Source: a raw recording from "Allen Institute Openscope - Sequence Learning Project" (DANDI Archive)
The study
Head-fixed mice on a running wheel passively watch three 2 s natural movie clips (A, B, C) during two-photon imaging of four visual cortical areas at two depths each. It asks whether cortical neurons come to predict a learned sequence, and whether this is common to several areas.

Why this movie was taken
One recording of many, not chosen for its content; it may be uneventful. Training session, random-order block after 500 A-B-C repeats (1 earlier training session on record), 66 min in. Awake female mouse 703102, Cux2-CreERT2;Camk2a-tTA;Ai93; lateromedial visual cortex (LM), 263 µm deep. GCaMP6f in upper-layer excitatory neurons brightens when a cell fires. Left: fluorescence, fixed contrast. Right: same field, dF/F against each pixel's clip median, 0% (black) to +48% (white), so steady brightness is not shown. Flickering speckle is noise. 142 frames, 0-59.32 s, about 0.42 s apart, each averaging 4 raw frames; smoothed; motion-corrected by the authors; bleaching uncorrected; 1.17 µm pixels. Onsets (s), back to back: A -1.2, grey 0.8, A 2.8, C 4.8, C 6.8, B 8.8, grey 10.8, B 12.8, B 14.8, grey 16.8, B 18.8, C 20.8, A 22.8, A 24.8, grey 26.8, C 28.8, C 30.8, C 32.8, grey 34.8, C 36.8, A 38.8, C 40.8, grey 42.8-50.8, C 50.8, A 52.8, C 54.8, A 56.8, grey 58.8. Running (cm/s, 3 s means from 0 s): 10 29 32 2 2 27 31 33 30 14 1 14 26 36 38 38 38 35 40 39.

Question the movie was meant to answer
Which cells, if any, change in brightness, when, and does this relate to clips, grey screen or running?

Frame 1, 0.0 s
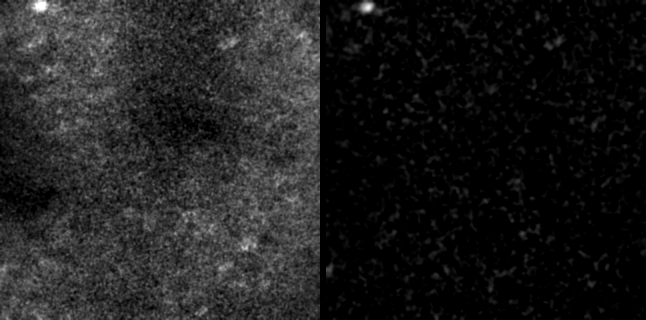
Excitatory neurons of upper-layer lateromedial cortex, a higher visual area receiving strong input from V1, are being read out through GCaMP6f. When such a cell fires, calcium enters through voltage-gated channels, binds the indicator and brightens it within tens to hundreds of milliseconds; the signal then decays over roughly a second or less, longer after bursts. Excitatory drive, local inhibition and running-linked neuromodulation together set who fires, and in mouse visual cortex activity is generally sparse. Here the learned A-B-C order is broken, so a cell's response can be compared across clips, grey screen and locomotion rather than sequence position alone.

At this moment, 1.2 s into clip A with the mouse running at a modest average speed, few cells are firing strongly. Quiet-looking cells need not be silent: in this mouse line, population-scale imaging often misses more than 90% of single spikes [PMC8060029]. One neuron at the edge of the field is clearly active: its compact, soma-sized signal stands out both in raw fluorescence and above its own median, so it is not merely a well-labelled cell. Whether clip A drove it cannot be told from one frame. A few other somata are faintly visible but close to baseline, within a diffuse glow that is probably neuropil, the mesh of labelled dendrites and axons. The darker zones are probably shadows of overlying blood vessels rather than silent tissue.

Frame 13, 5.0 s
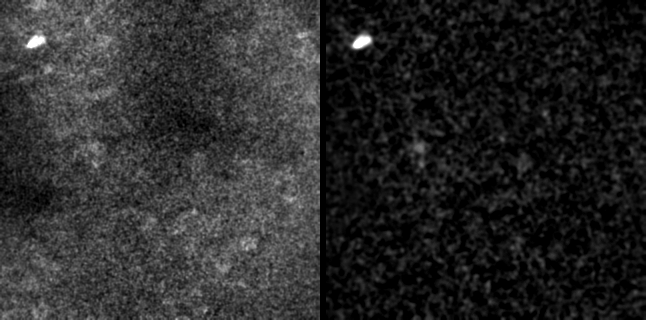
As the second clip A played, a few neurons fired in staggered fashion rather than as a group. Over the grey screen, the edge cell faded toward baseline, as expected when firing stops and calcium is cleared. About 0.6 s into A, a neuron on the far side of the field rose briefly. By 1.4 s, a previously silent cell near the first had become intensely active, with faint process-like signal beside it that is probably its dendrites, and a more central neuron lit as a ring because GCaMP is normally excluded from the nucleus.

Just after the switch to C the intense cell is still bright, so C did not start its response; the ring has largely faded, with only weak signal at and beside it. The intense cell was silent at 1.2 s into the preceding A, and the edge cell stayed weak at a similar point in this one, so neither follows A reliably. Mean running rose from 10 to 29 cm/s, possibly raising gain, but most cells stayed quiet.

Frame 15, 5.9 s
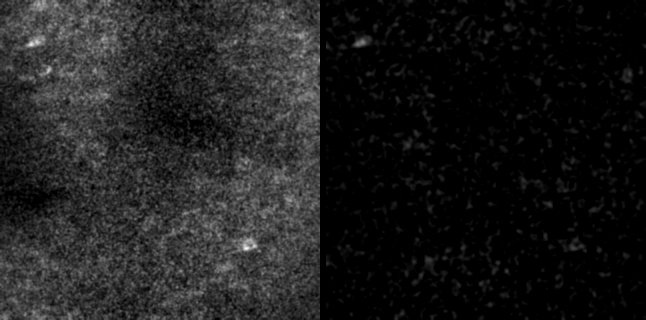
The intensely active cell has probably stopped firing or slowed sharply: its signal, saturated at 5.0 s, falls steeply by 5.5 s and is only weakly above its median by 5.9 s. That pace fits calcium being pumped out and buffered while GCaMP6f releases it, though the saturated start prevents measuring a full decay time. Its burst therefore straddled the A-to-C switch and faded during C, with no sign of a sustained C response. The ring cell's remaining signal has also sunk into the noise.

About 1.1 s into C, no neuron has replaced them with a strong transient. A soma on the opposite side of the field looks brighter in raw fluorescence from 5.5 s, but rises only slightly above its median, so any firing was weak. The diffuse signal also drops by about 4% of baseline, by much the same amount in vessel shadows as in labelled tissue. Clip light reaching the detector explains such an even change better than quieter neuropil, and it is far too small to account for the intense cell's fade. Fast running (about 30 cm/s) alone is not recruiting the population.

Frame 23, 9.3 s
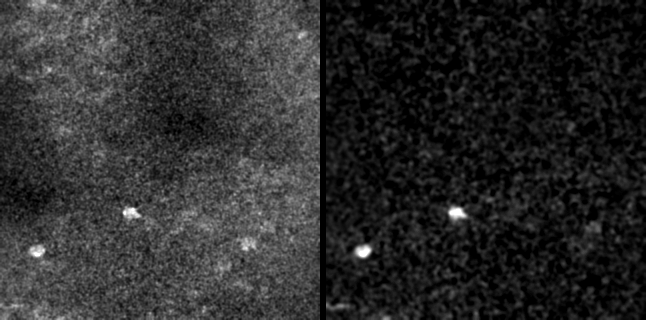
Two neurons on the same side of the field have begun firing strongly, close to the C-to-B switch. Both were still at baseline at 8.4 s, were clearly bright by 8.8 s, and brightened further by 9.3 s, so calcium was still accumulating, probably from several spikes. Their near-simultaneous rise suggests a shared input. B began at 8.8 s, too close to the rise, given the frame averaging, to separate an early B response from one to the end of C. Average running also dropped from 32 to 2 cm/s around 9 s, so slowing is another candidate. A thin streak at the field edge rose alongside them and is probably a neurite, though its parent cell is not visible.

A third soma across the field is weakly raised at 9.3 s, about 10% above baseline and 0.5 s into B, after being flat at 8.8 s; early B input could explain it, but one weak frame proves little.

The second C recruited little before this: one soma brightened weakly at 8.0-8.4 s and another only faintly at 7.6 s, after a clearer rise at 6.3 s late in the first C. The formerly intense cell did not fire strongly again, further weakening a C-driven explanation for its burst.

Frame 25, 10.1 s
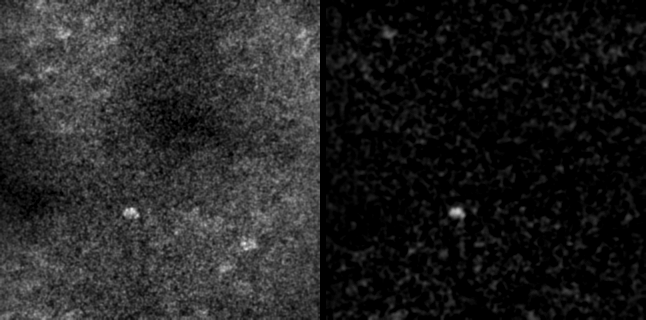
The two neurons that rose together have separated in time, so any shared input did not hold them in step. The outer cell had probably stopped or sharply slowed firing by 9.7 s, when its signal fell from saturation to a faint residue, and it is at baseline by 10.1 s. The more central cell brightened further at 9.7 s, consistent with additional spikes, then fell substantially but remains above its median. Its rise argues against a field-wide focus shift as the sole cause of its neighbour's drop. The neurite-like streak also vanished by 9.7 s.

Both responses faded before B ended at 10.8 s. They could reflect brief features early in B, late C input, or slowing; a sustained response to B or to low running speed (mean 2 cm/s for 9-12 s) is less likely. A distant soma brightens weakly at 10.1 s, but one frame cannot establish firing. Most cells remain quiet.

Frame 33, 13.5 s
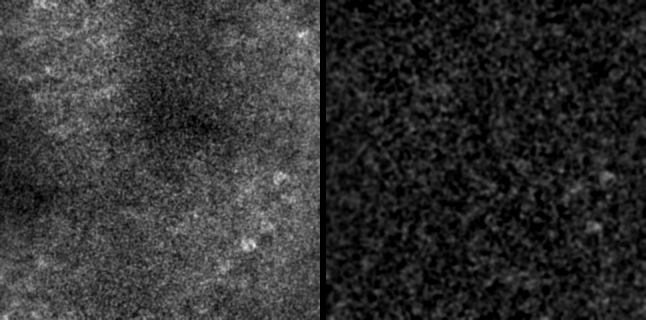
Firing passed to new single neurons as B gave way to grey. The distant soma I left unconfirmed did fire late in B: by 10.5 s it was a clear ring, gone by 11.4 s. The more central cell of the earlier pair sank toward baseline, while another well-labelled neuron brightened modestly and briefly.

A different neuron then fired strongly between 10.9 and 11.4 s, within about 0.6 s of the switch to grey at 10.8 s. It faded gradually and was nearly at baseline by 13.0 s, consistent with a burst or a few trailing spikes followed by calcium clearance. A response to B ending or to the grey screen, delayed B drive and spontaneous firing all remain possible. Low running (mean 2 cm/s) shows that this firing does not need locomotion.

B returned at 12.8 s, yet by 13.5 s neither of the earlier strong pair had risen, weakening early-B drive for those two. Two other somata are faintly raised. One of them is the soma that rose weakly 0.5 s into the previous B: it is about 10% above baseline at 13.0 and 13.5 s and was flat through grey at 12.2 and 12.6 s, so a weak early-B response in that cell now looks plausible. The diffuse signal also rises, as it did early in the previous B, and by the same amount in vessel shadows as in bright tissue, so clip light reaching the detector is the likelier cause than neuropil input or focus.

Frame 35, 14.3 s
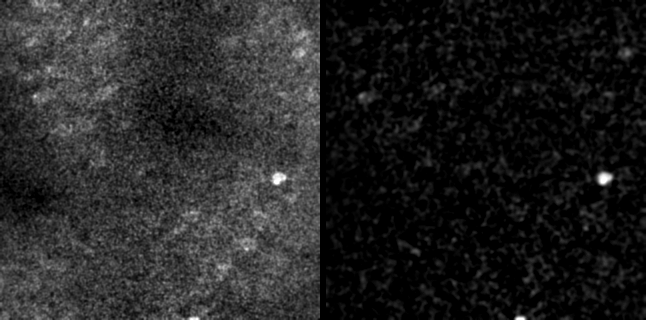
Two widely separated neurons have fired strongly about 1.5 s into B. One is a soma that was only faintly raised at 13.5 s and still near baseline at 13.9 s. By 14.3 s it saturates the dF/F scale and stands out in raw fluorescence, so several spikes probably arrived within that single frame interval. The other, cut off by the field edge, was not evident at 13.9 s and rose in the same step. The joint onset permits a shared input, perhaps a feature late in B, but one coincidence cannot show it. The next B, starting at 14.8 s, offers a test at about 16.3 s.

The soma that rose early in both B presentations is back near baseline by 13.9 s, so its response is confined to the clip's first second. The diffuse signal falls while the two strong cells brighten, just as it did late in the previous B; it follows the clip's own time course, so it is no gauge of how active the population is. A distant soma is weakly raised at both 13.9 and 14.3 s, suggesting modest firing. Mean running is still 2 cm/s for 12-15 s, then climbs to 27, so arousal preceding movement is another candidate.

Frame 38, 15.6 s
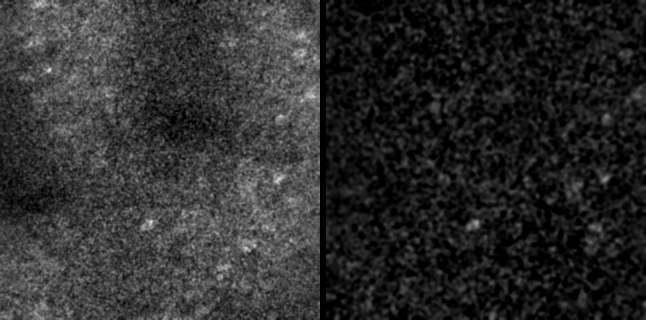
The two neurons that rose together again part company, so any shared drive was brief. The edge-cut cell has faded to a trace by 14.7 s, while the intense soma brightens further, probably with additional spikes. Still saturated at 15.1 s, it is only weakly above its median by 15.6 s, so firing has probably stopped or slowed sharply. Its transient began late in the previous B and ran past the switch to the next B at 14.8 s. Whether it repeats near 16.3 s remains to be tested.

The soma that rose weakly early in the two previous B presentations does so a third time, about 10% above baseline at 15.1 and 15.6 s. Three repeats at the same delay, after C, after grey and after B, make weak early-B drive likely, whatever clip or screen came before. A more central neuron fires moderately by 15.1 s, about 0.3 s into B, with a short protrusion that may be a proximal dendrite, and stays raised at 15.6 s; it was silent early in the other two B presentations. Mean running climbs from 2 to 27 cm/s around 15 s, so for that cell locomotion-linked arousal is an equal candidate. The diffuse signal increases by 15.6 s as it did at this point in both earlier B presentations, once while the mouse was nearly still, so running onset need not be its cause.

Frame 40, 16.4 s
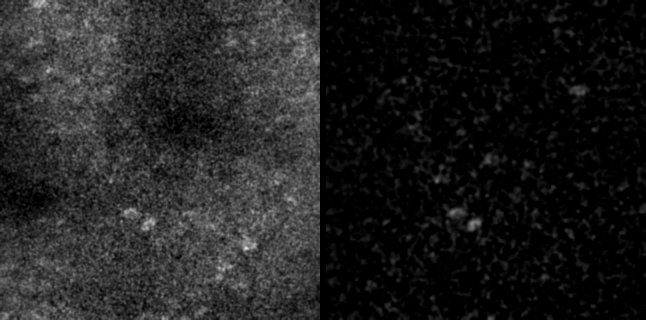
No neuron repeated the strong late-B burst: by 16.4 s, about 1.6 s into B, both the intense soma and the edge-cut cell lack a strong rise. Well-labelled somata keep their places, so their joint firing was either unreliable B drive or related to something else, such as arousal before running.

The moderately active central neuron stays raised at 15.6 s, sinks to near baseline at 16.0 s and is up again by 16.4 s. Two short bursts with clearance between them can explain this, since GCaMP6f signal in the intense soma fell just as fast; the field did not slip sideways as running picked up (mean 27 cm/s), though a brief change in depth cannot be excluded. Three other scattered somata are weakly raised at 16.0 s. One of them persists at 16.4 s, so modest firing there is better supported. The soma that rises early in B is already back at baseline by 16.0 s.

An immediate neighbour of the returning neuron brightens by 16.4 s in raw fluorescence too, probably through a few spikes. It occupies the place of the more central cell of the pair that fired at the C-to-B switch, so it has now been active both early and late in B. Running has not broadly raised activity.

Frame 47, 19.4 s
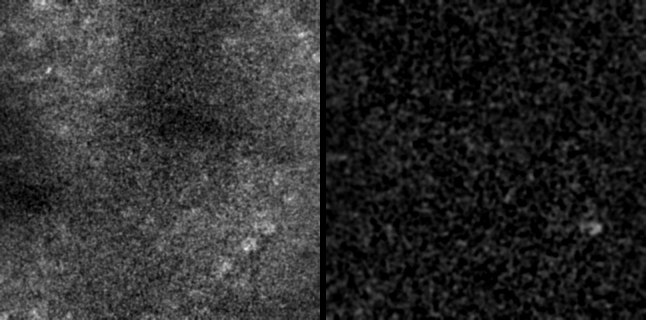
Two adjacent central neurons kept firing across the switch from B to grey at 16.8 s, but not in step. One stands out alone as a ring at 16.8 s. Its partner dominates at 17.2 s while the first fades, then lingers more weakly at 17.7 s. The partner's drop and rebound probably reflect separate spike bursts, since the field does not slip sideways here. Both are quiet by 18.5 s, so a delayed B or B-offset response fits no better than spontaneous firing. The neuron that fired strongly just after the previous switch to grey rises again at 17.2 s, 0.4 s into this one, but only weakly; a response to B ending or to grey is possible.

A different neuron, cut by the field edge, fires late in grey: it is raised at 18.5 and 18.9 s, so the third B of this run cannot have started it.

About 0.6 s into B, the soma that rose weakly early in all three earlier presentations is moderately bright in raw fluorescence and about 15% above baseline, after at most a faint rise at 18.9 s. Four rises in four presentations, at both low and high running speed, make it the first cell here with a repeatable link to a clip. The central pair stays silent. The diffuse increase is the same as early in each other B, evenly in shadows and tissue, so it probably reflects clip light rather than brain movement.

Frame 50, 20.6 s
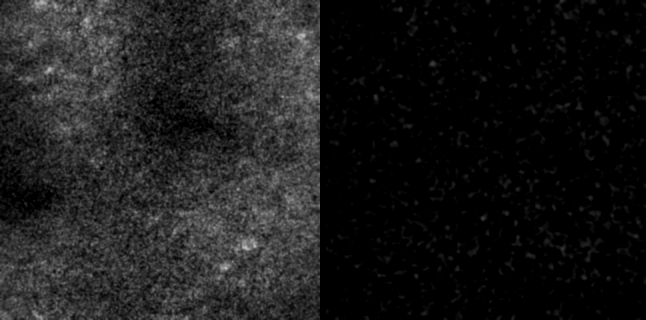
Few neurons fire strongly through the rest of B, and almost none stands out by its end. The soma that was moderately bright at 19.4 s fades by 19.8 s and is nearly lost by 20.2 s, so its firing was brief and did not outlast early B, as in the earlier presentations. A second neuron, nearer the field edge, is weakly raised in both raw fluorescence and dF/F at 19.8 and 20.2 s, probably from a few spikes, and is gone by 20.6 s. Another soma brightens at 19.8 s only, too briefly to confirm during running (mean 31 cm/s).

The intense soma and edge-cut cell that fired about 1.5 s into an earlier B now stay quiet through 1.8 s, a second failure to repeat that makes reliable late-B drive less likely.

At 20.6 s the diffuse signal drops abruptly across the field, as it did at the end of each earlier B. Its fall below the grey-screen level within one frame interval, in step with the clip and by a similar amount in shadows and tissue, fits the clip's light level reaching the detector better than neuropil quieting or a focus change.

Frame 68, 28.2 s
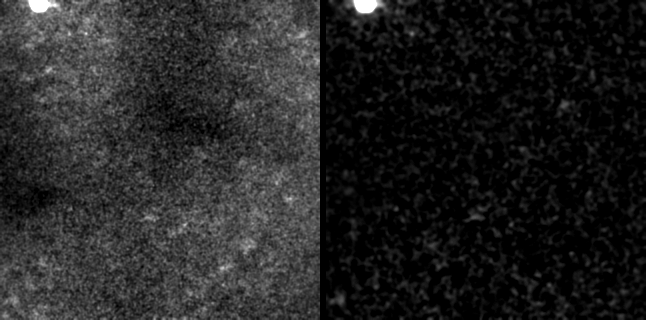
The most active neuron now is one cut by the field edge. It fires intensely 1.4 s into grey, saturating both raw fluorescence and dF/F, with faint signal beside it that may be a process. Its soma lies where the edge cell active at the start of the movie lay, so this neuron has fired in clip A and in grey. It flickered weakly at 25.7 s, during the second A, and at 26.5-26.9 s around the switch to grey, was back at baseline at 27.3 s, and then rose abruptly by 27.8 s, 1.0 s into grey. Running averages 30 then 14 cm/s, so slowing is a candidate, alongside delayed A or offset drive and spontaneous firing. A second, central neuron fires at 27.3 s, 0.5 s into grey, as a small ring with one bright side. The neuron that fired just into the B-to-grey switches stays quiet at this A-to-grey switch.

About 1.1 s into C, two separate somata were moderately bright, probably from a few spikes. One sits at the place of a central neuron active around 15-17 s in B, so it is not tied to one clip. Both were near baseline by 23.1 s, early in A. C resumes at 28.8 s, so about 29.9 s tests whether they repeat. Through fast running most neurons stayed quiet, again arguing against broad recruitment by locomotion.

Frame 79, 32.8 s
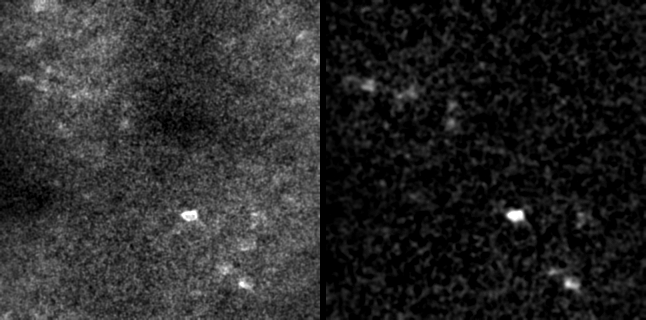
Several scattered neurons have fired together at the end of the second C, while the mouse was nearly still. One previously quiet soma saturates dF/F at 32.8 s and shows a ring in raw fluorescence. Another is moderately bright and a few are weakly raised, yet all were near baseline at 32.0 s, and only one different soma was faintly up at 32.4 s. The third C is only beginning at 32.8 s, which leaves it almost no time to have driven them. Late C input is possible, but late in the first C, at 30.3 s, a different soma fired moderately with little company. Mean running is 1 cm/s for 30-33 s, then 14, so arousal before movement is another candidate, as at 14.3 s. The diffuse signal also rises, more in bright tissue than in vessel shadows, so neuropil activity or a small focus change may contribute here beyond the clip light.

Meanwhile the edge-cut cell stayed saturated at 29.0 s, then faded through 31.1 s and was gone by 32.0 s, consistent with a strong burst followed by slow calcium clearance, perhaps prolonged by trailing spikes. The small central ring that fired just into grey brightened again at 28.6-29.0 s, across the switch to C. At 29.9 s no other soma was more than faintly raised, so the moderate responses seen 1.1 s into the earlier C did not recur.

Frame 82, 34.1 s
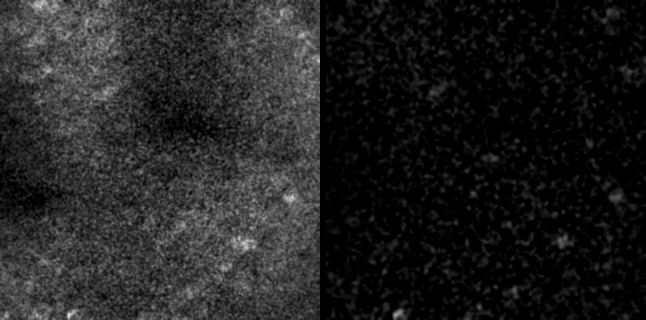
The joint firing at the end of the second C was brief and did not become a sustained response to the third. The weakly raised somata on the far side of the field are lost by 33.2 s, while the intense neuron is still bright, with a process-like signal beside it. That neuron then drops to a faint trace by 33.7 s and is at baseline by 34.1 s; its moderately active neighbour fades too. Calcium clearance after a short burst could explain this. The soma also turns from a ring into an open arch as it dims; the field did not slip sideways, but a small change in depth as running resumes (mean 1 then 14 cm/s) remains possible.

One neuron cut by the field edge appears at 33.7 s and persists at 34.1 s, probably from a few spikes about 0.9 s into C. Other somata are only weakly raised. The diffuse signal peaks at 33.2 s at about twice its level at the same point of an earlier C, then falls. Its usual clip-locked rise probably reflects clip light, but the excess is larger in bright tissue than in vessel shadows, so brief neuropil activity or a focus change probably adds to it. This running onset brings no lasting recruitment of somata.

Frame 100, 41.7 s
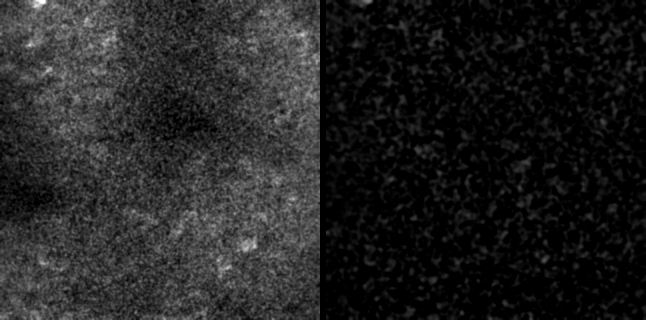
A small group of neurons fired during the fourth C of a run interrupted once by grey, then the population fell quiet again. About 1.1 s into this clip, at 37.9 s, an edge-cut cell is intensely bright, saturating dF/F by 38.3 s, a soma across the field is strongly bright, and a third is moderately raised as a nucleus-excluding ring. The ring is the neuron that fired late in B at 10.5 s, so it is not tied to C. None stood out at 36.6 s, late in grey, so C input is plausible. However, the C that followed the previous grey recruited nobody strongly at the same delay, so grey-to-C change alone does not explain the group.

By 39.1 s the edge-cut cell is a trace, consistent with calcium clearance, and a different soma below the faded bright one is active 0.3 s into A; its firing could have begun late in C. It is gone by 40.0 s.

Earlier, at 34.9-35.3 s, the soma that fired at 11.4 s and weakly at 17.2 s rose again, within about 0.5 s of the switch to grey. That is a third such switch, now after C rather than B, so a response to grey onset or clip offset in this cell gains support despite its silence at 26.8 s. The edge-cut neuron active in the third C also fired again late in grey, at 36.2 s.

At 41.7 s, 0.9 s into C, the group is silent, slightly early for a firm test. The diffuse signal keeps following the clips. Running meanwhile climbs to 36 cm/s without broad recruitment.

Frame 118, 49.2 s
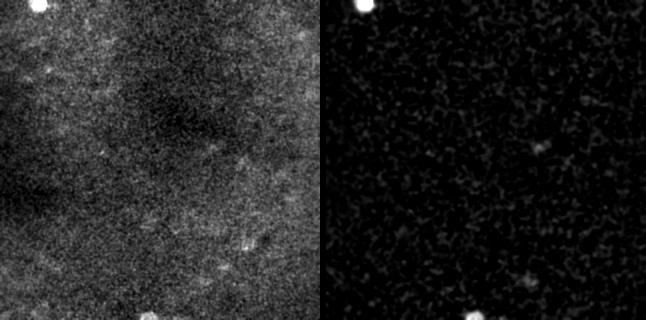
Grey screen now hosts the longest-lasting firing so far, in two neurons cut by opposite edges of the field. Both were quiet at 44.2 s, and they rose one after the other, the first by 45.0 s and the second by 45.4 s; both saturate dF/F by 46.3 s and are still bright at 49.2 s. One also saturates raw fluorescence, with a process-like extension at 48.0 s. Nearly 4 s of signal outlasts a single GCaMP6f transient, so both probably fired repeatedly. A small central soma or dendrite joined strongly by 46.3 s and is fading, while another soma is weakly raised.

Both edge neurons have fired in grey before: the second is the cell that fired intensely from 27.8 s and the first the one raised at 18.5-18.9 s. Neither did so in every grey period, and the second was also active in clip A at the start and flickered at 42.5 s, late in C. No clip was on, and the 2 s of near-quiet after C ended argues against a prompt offset response. Earlier grey periods here lasted 2 s, so the rise falls near when a clip would usually return, at 44.8 s. An expectation-related signal is possible, but spontaneous firing fits as well.

The group active 1.1 s into the previous C did not recur at 42.1 s, and the soma that rose at three earlier grey onsets stayed quiet after 42.8 s. Running is steady at 38 cm/s, so a locomotion change is unlikely to be the trigger, and most cells remain quiet.

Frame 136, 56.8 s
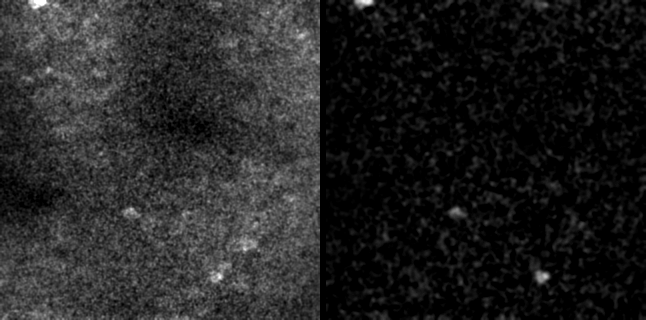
The long firing in grey ended separately in the two edge-cut neurons. One was only a trace by 50.5 s, before C began, so clip onset did not silence it. The other was weak by 51.7 s and near baseline at 52.2 s, rose again modestly at 52.6-53.0 s, probably from new spikes, and was lost by 54.3 s. A signal returns at that edge at 56.8 s; renewed firing is likely, though a small change in depth can also carry an edge cell in and out.

Single neurons fired briefly in the clips. A previously quiet soma rose about 0.9 s into C, peaked strongly at 52.2 s, and was fading by 53.0 s. In A, an elongated cell was faint at 53.0 s, flared to saturate dF/F at 53.4 s, 0.6 s into the clip, and was almost gone by 53.8 s; no earlier A evoked such a flare in it. In the next C, another soma was bright only at 56.0 s, 1.2 s in, while the soma from the previous C stayed silent, so reliable C drive of either lacks support. At 56.8 s a neighbour of that silent soma and a more central neuron stand out, both already faintly raised at 56.4 s. A has only just begun, so late C input or spontaneous firing fits better. The central one is the partner cell active at 8.8-10.1 and 16.4-17.7 s.

The diffuse signal was low at 54.3 s, late in A, and recovered with C, as at these points in earlier clips, so it probably tracks clip light. Running stayed at 35-40 cm/s without broad recruitment.

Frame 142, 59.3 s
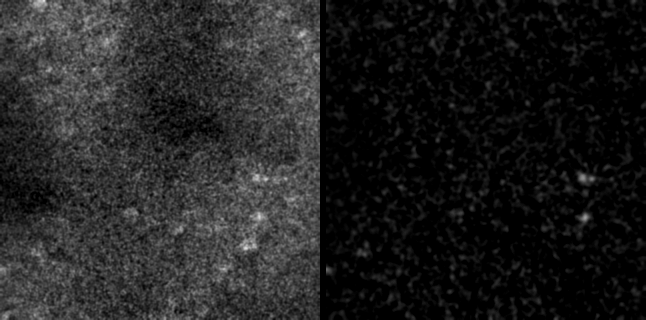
The neurons that were active as C gave way to A fell quiet during A rather than being held up by it. The edge-cut cell and the lower bright soma dimmed by 57.2 s and were at most traces by 57.6 s, fitting calcium clearance after brief firing. The more central soma weakened and then brightened again at 57.6 s, possibly from extra spikes, but was lost by 58.5 s. Two other somata rose only weakly and briefly, so late A showed almost no strong firing.

Two neighbouring neurons are now moderately active, 0.5 s into grey. One is the soma that fired at 11.4, 17.2 and 35.3 s, each time within about 0.6 s of a clip giving way to grey. It has now risen at four of seven such switches, after A, B or C, and at no other stimulus onset, so an offset or grey-onset response is likely but unreliable. Its neighbour was perhaps faintly raised at 58.9 s, so delayed A drive or spontaneous firing remains possible there.

Running stays near 40 cm/s. Over the whole minute, firing remained sparse and mostly changed hands among cells. One weakly responding soma rose in the first second of all four B presentations and not at any other clip or grey onset. No other neuron followed a clip, grey or running reliably, though few repeats limit that conclusion. The diffuse signal was flat in grey and repeated the same rise and fall in each clip, so it probably reflects clip light more than neuropil.

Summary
Cux2-lineage excitatory neurons in lateromedial cortex combine visual, recurrent and state-related inputs. Spiking admits calcium, GCaMP6f brightens, and the signal fades as calcium is cleared. Here strong firing stayed sparse and passed between small, changing sets of cells. One neuron fired intensely across A to C at 5.0 s. A pair rose at the C-to-B switch (8.8-9.3 s), leaving one member bright at 10.1 s. Two separated cells fired late in B at 14.3 s, and two neighbours across B to grey (16.8-17.7 s). Small groups appeared at 32.8 s and 37.9 s during C, and an elongated cell flared in A at 53.4 s. Some cells recurred. An edge-cut neuron active in A at 0.0 s fired strongly at 28-29 s in grey and again, with a second edge-cut neuron, in extended grey (about 45.0-49.2 s), probably through repeated spiking. A weak soma rose early in every B (9.3, 13.0-13.5, 15.1-15.6, 19.4 s), and another just after several switches to grey (11.4, 17.2, 35.3, 59.3 s). Most cells stayed near baseline throughout, though single spikes are often missed at this scale in this mouse line [PMC8060029].

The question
The movie answers this partly. Which cells brighten, and when, is clear for strong transients: 5.0, 9.3, 14.3, 28.2, 32.8, 37.9 and 46.3-49.2 s. Most are not linked to a clip: late-B firing at 14.3 s failed to repeat at 16.4 and 20.6 s, and the 37.9 s group appeared in only one of ten C presentations. The exception is a weak soma, raised by 10-16% within about 0.6 s of all four B onsets and at no other stimulus onset. A second cell rose after four of seven switches from a clip to grey, suggestive but unreliable. Other cells fired in some grey periods, so a clip is not required. Sustained fast running (41.7 s, 59.3 s) brought no broad recruitment, and cells fired at low speed too (10.1, 14.3, 32.8 s). The field-wide glow follows the clips, evenly in vessel shadows and tissue, and shows the same clip-locked pattern in this mouse's other sessions whether still or running; it is best read as clip light reaching the detector, not population activity. Few repeats and three-second running averages prevent excluding weak tuning. Sequence prediction cannot be judged from this clip alone.

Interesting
1. One weakly active soma responded early in all four B presentations, after C, grey or B, at low and high running speed, while the strong bursts near B did not repeat. A small, dependable visual response may hide beneath larger, unrelated bursts. Confidence is moderate: four of four, but found among many cells. Test it on all B repeats in the block and in the A-B-C order.

2. One neuron fired within about 0.6 s of four of seven switches to grey, after A, B or C. An offset or grey-onset response would fit, with failures at 0.8, 26.8 and 42.8 s. Confidence is low to moderate. Compare every clip-to-grey switch, and ask whether the surprise of grey after trained A-B-C matters.

3. Two neurons at opposite edges fired for seconds in prolonged grey, rising at 45.0 and 45.4 s, near when a clip would usually have returned (44.8 s). Both had also fired in an earlier grey period, but not in every one. This could reflect expectation, a preference for grey or spontaneous activity. Confidence is high in the firing, low in expectation. Compare many long and short grey periods, aligned to the missing onset.

